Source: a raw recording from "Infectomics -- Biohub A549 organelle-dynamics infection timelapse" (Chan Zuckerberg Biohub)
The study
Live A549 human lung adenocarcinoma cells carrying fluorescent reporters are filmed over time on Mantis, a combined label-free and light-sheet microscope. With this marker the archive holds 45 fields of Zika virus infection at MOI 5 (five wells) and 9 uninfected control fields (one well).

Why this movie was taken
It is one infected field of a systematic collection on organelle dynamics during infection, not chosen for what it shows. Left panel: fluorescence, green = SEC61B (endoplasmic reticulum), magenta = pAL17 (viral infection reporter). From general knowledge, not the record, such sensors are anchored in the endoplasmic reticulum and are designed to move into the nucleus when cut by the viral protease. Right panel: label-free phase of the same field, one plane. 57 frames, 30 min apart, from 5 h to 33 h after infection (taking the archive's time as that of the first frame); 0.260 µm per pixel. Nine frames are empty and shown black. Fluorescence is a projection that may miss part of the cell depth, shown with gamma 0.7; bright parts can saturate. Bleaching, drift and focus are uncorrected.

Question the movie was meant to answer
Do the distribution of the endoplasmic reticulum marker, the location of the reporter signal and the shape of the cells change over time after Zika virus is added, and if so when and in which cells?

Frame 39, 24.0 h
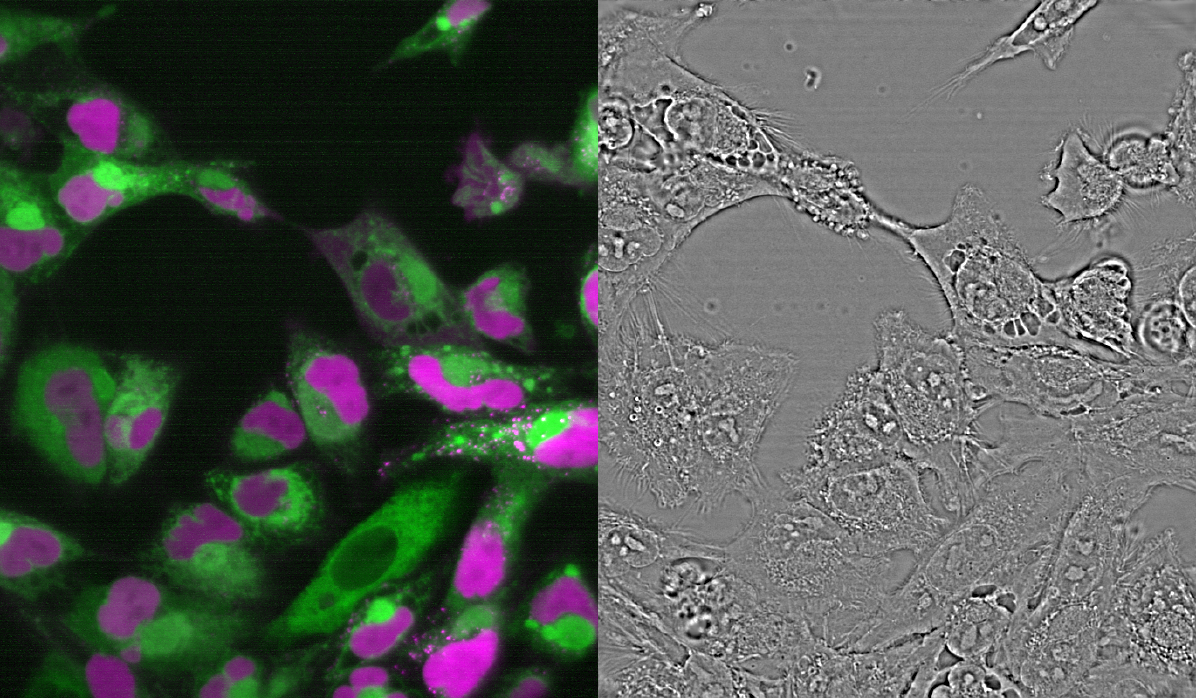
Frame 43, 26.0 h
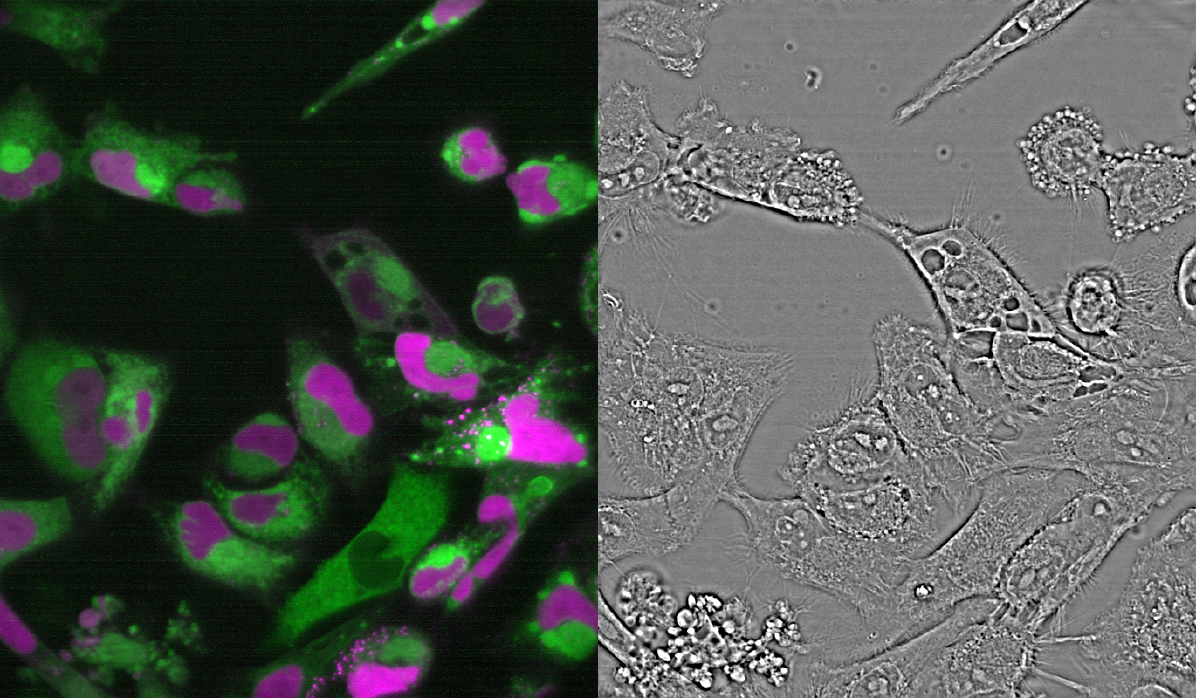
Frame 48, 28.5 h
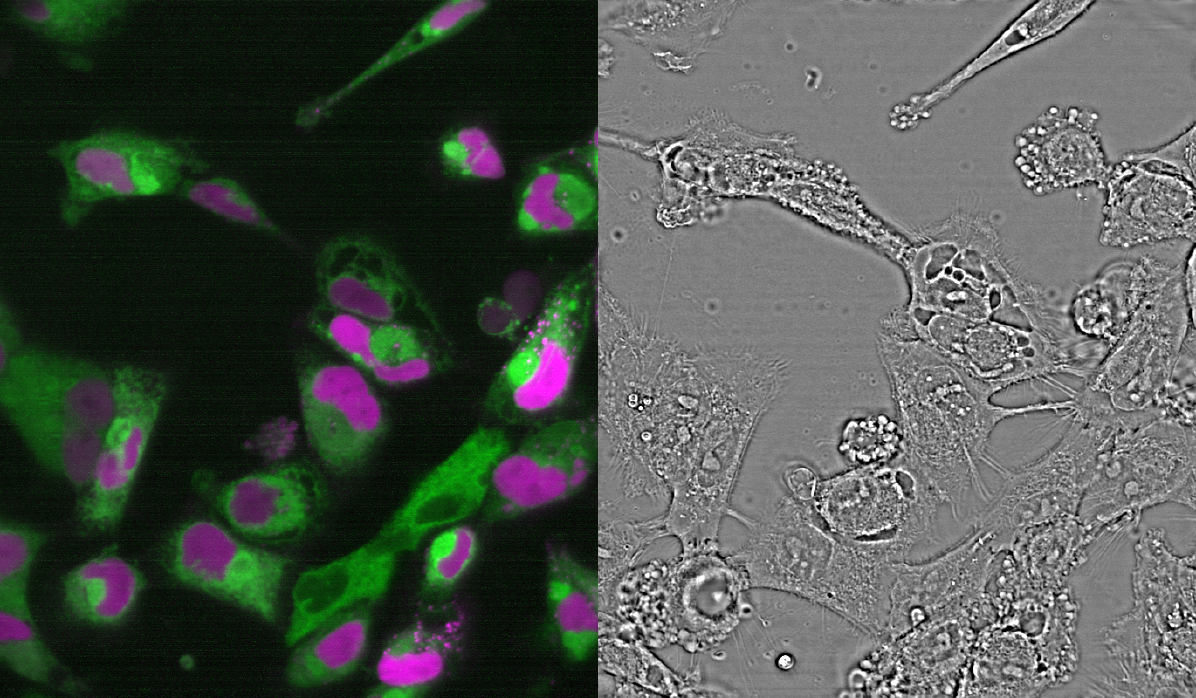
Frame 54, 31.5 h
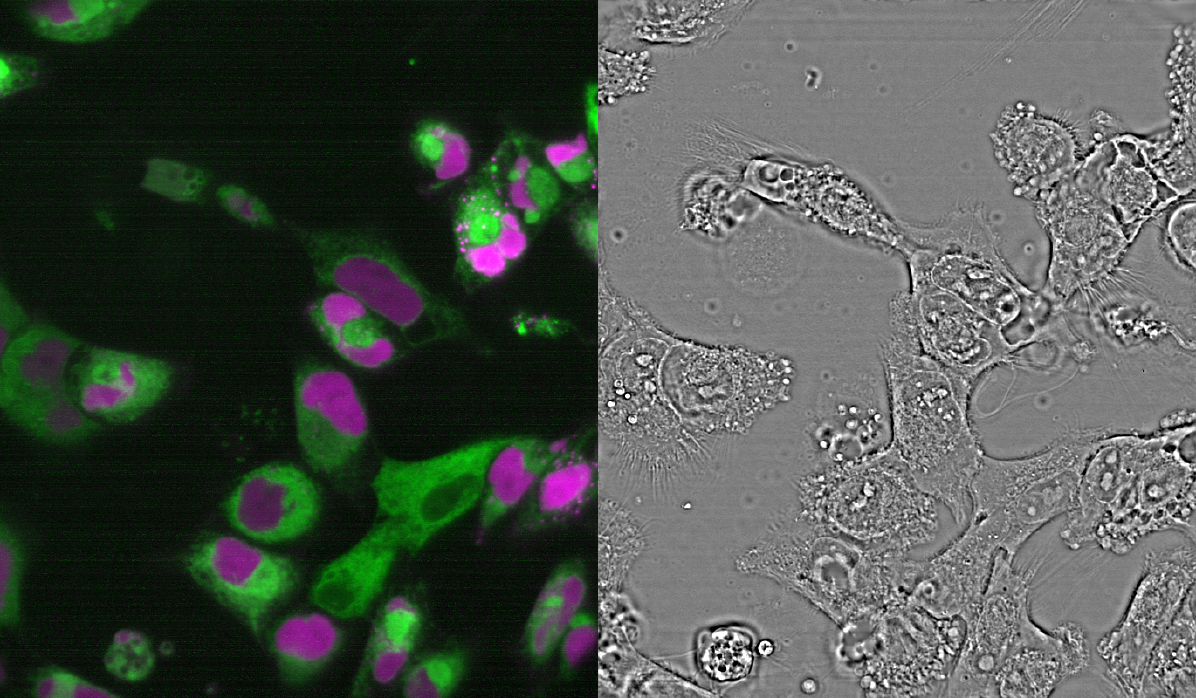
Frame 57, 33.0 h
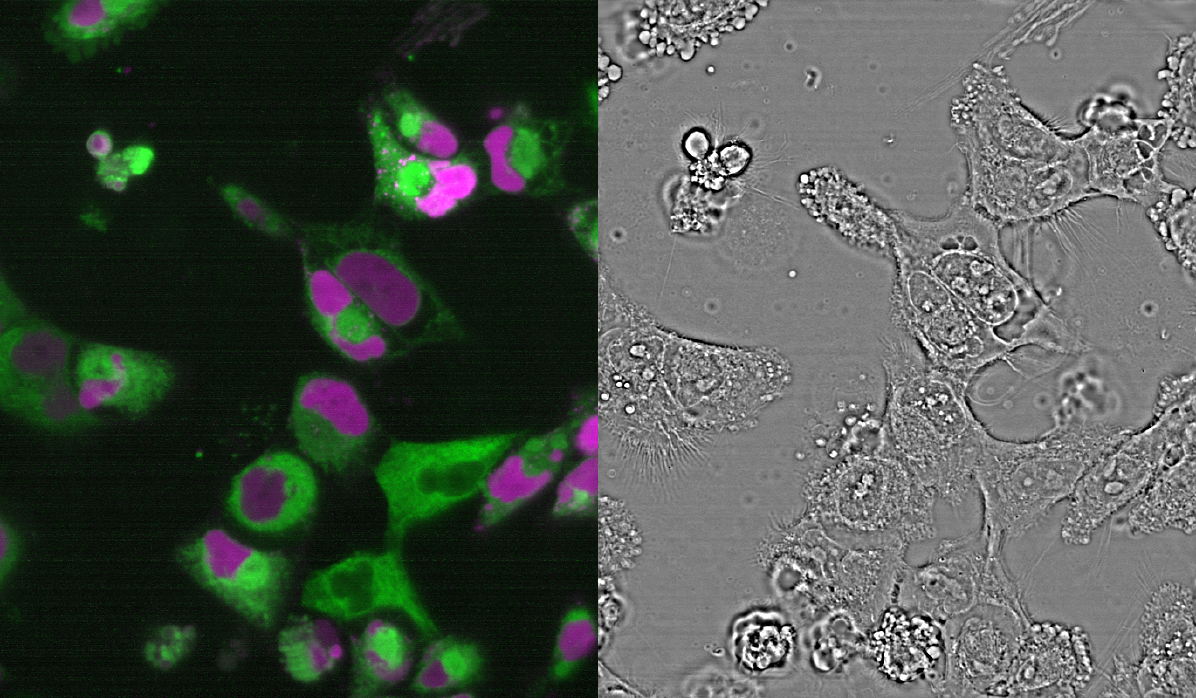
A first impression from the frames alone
A cell vacuolates, spills nuclear reporter, then recovers with its ER mass dispersed and its nucleus about twice as large. Seen: nuclear pAL17 falls by more than half between 23.5 and 24.0 h while the cytoplasm fills with reporter and vacuoles open. By 27.0 h the nucleus has refilled. By 30.5 h most vacuoles are gone, the juxtanuclear SEC61B mass is a fine mesh and the smooth nucleus is about 220 µm², up from about 100. Other work links Zika vacuolation to paraptosis-like death, but this cell survives to the end and seems to undo its ER compaction. Inference: envelope rupture and repair, or mitotic entry without division (which would explain the larger nucleus at undiluted reporter concentration), with loss or dispersal of the presumed replication compartment.

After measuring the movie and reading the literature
One infected nucleus leaks, then refills
In one Zika-exposed cell, vacuoles opened, the infection reporter spilled from the nucleus into the cytoplasm and was then re-concentrated in the nucleus, while its bright clump of endoplasmic reticulum faded, and the cell was still spread when filming ended; the cause is untested.

Not tested: nothing in this film marks the nuclear envelope, DNA, membrane integrity or viral RNA, and there is no depth information. What follows is one cell, with a cause inferred.

Infected cells here gather their endoplasmic reticulum into a bright mass beside the nucleus, while the infection reporter collects inside it. At 23.5 h one such cell held 12 times more reporter in nucleus than cytoplasm, and small vacuoles were appearing. Half an hour later nuclear reporter had fallen 63% and cytoplasmic reporter had risen about threefold, while the cell's total fell only 17%. That is a spill. The ratio reached 1.0 at 25.5-26.0 h and returned to 17 by 28.5 h. A neighbouring nucleus changed little over this time, and the cell was followed without a break.

The ER mass fell from 449 to 110 by 28 h, against about 30% decline in the adjacent cell. But total SEC61 and total reporter both dropped by about three quarters in hand-drawn outlines, so dispersal is not shown; loss, degradation or exit from the projected depth are possible. Most vacuoles were gone by 30.5 h and the cell was still spread at 33 h.

The nucleus did not double relative to its earlier size. It measured 153-171 µm² just before, about 104 after and 210-247 at the end, and a looser threshold gave up to 211-231 earlier. The gain is modest and could be flattening.

Failed division is the hardest rival to dismiss. The cell never rounded over six frames and kept an ER rim at first. Yet a dividing cell in the same movie was also flat and read a similar ratio in its first frame, and that ratio mask performed poorly on the target, so I put this rival at about 15%. Interphase loss of the nuclear barrier, through rupture or failed transport, is my preference at about 60%. Projection could exaggerate the 25.5-26 h equalisation and ER loss, but does not easily explain the cytoplasmic rise.

The sequence was found in 0 of 3 other infected movies, using a crude search. Clear vacuolation appeared in 2 of those 3, and only 1 of 6 clearly vacuolated cells, this one, spilled its reporter; vacuoles also regressed in one A3 cell. It was not seen in frames sampled from two uninfected fields.

Vacuolation and nucleoporin cleavage in Zika infection are published. The nearest paper I opened infers that ER centralisation is irreversible. What remains new is one cell that appears to leak, recover and lose its ER mass. I found no such report, but a key vacuolation paper could not be opened. The record says nothing of it.

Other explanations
1. Import failure without rupture (energy or Ran-gradient collapse, nucleoporin cleavage): included in the inferred class and not separable. The fast fall does not exclude it, because a small freed reporter could leak within minutes. Published ZIKV protease action on nucleoporins makes it plausible (PMC7354628, opened).
2. Mitotic entry without division, about 15%. AGAINST: no rounding over six frames (24.0-26.5 h), ER rim at 24-25 h; in 2 of 2 dividing cells measured, reporter in the ER-poor region fell below its surround (0.83 main; 0.43, 0.31 B2). FOR, and against my reading: the main-movie dividing cell was still flat and read 1.16 in its first frame, overlapping the target's 1.22, 1.01 and 1.16; and this mask read only 1.39 in the target before the event, versus 12.2 by discs, so the ratio test is weak. DNA content is unknown.
3. Reversible plasma-membrane injury or osmotic crisis as first event, about 10%. FOR: vacuoles and loss of total reporter. AGAINST: total SEC61, a membrane protein, fell equally, and cytosolic reporter persisted for about 2.5 h.
4. Projection: the nucleus or ER mass partly leaving the projected depth, about 10% for the main spill, higher for the 25.5-26 h equalisation and the ER loss. It does not easily explain the cytosolic rise at 24.0 h.
5. Flattening rather than volume gain: not excluded.
6. Cell replacement, bleaching or display scaling: under 3%.
7. Fusion or engulfment by the abutting neighbour: unlikely; nuclei keep different brightness, but not tested.

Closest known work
Nearest opened: PMC10754076, live imaging of flavivirus ER clusters merging into a perinuclear replication compartment; authors infer an irreversible trend of ER centralisation induced by viral proteins. Same: compact perinuclear ER mass. Differs: here the mass fades in one cell. New, if real: that fading, with transient nuclear spill and recovery.
PMC7508361 (opened): ZIKV-infected myoblasts, paraptosis-like vacuolation and nuclear alterations by EM. Same: vacuolation. Differs: no live leakage and recovery in the passages read. It cites Monel et al. 2017 (PMC5470047), massive vacuolation and paraptosis-like death, which I could not open; it is the main unread paper.
PMC7354628 (opened): DENV/ZIKV NS2B3 cleaves nucleoporins, envelope distended. Differs: no transient equalisation in the passages read.
PMC9640912 (opened): similar ER-anchored NLS reporter filmed in dengue; the passages read describe accumulation in the nucleus, not leakage.
PMC8657813, PMC11123513 (abstracts only): interphase envelope rupture and repair, without virus. Only excerpts of the opened papers were read.

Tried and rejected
Drop detector: found the target at frames 38-39 and real divisions, so it can detect a spill, but linking is crude. After filtering it gave 26 candidates: 13 in the main movie including the target (6 others viewed) and 13 elsewhere (12 viewed). Those viewed were divisions, blebbing or dying cells, moving cells or linking errors.
A check's backward track from frame 35 jumped to other regions and was discarded; a check re-tracked it, merging with neighbours before about frame 18. Cell totals depend on hand outlines.
A check viewed nine further places: three clearly vacuolated cells counted (one main, two A3), others with few, ambiguous or no vacuoles not counted. A B2 cell with surrounding spaces collapsed at frames 50-52. My earlier wording 'a quarter' of those crops was not a count and is withdrawn, as is '3 of 3' for vacuolation.

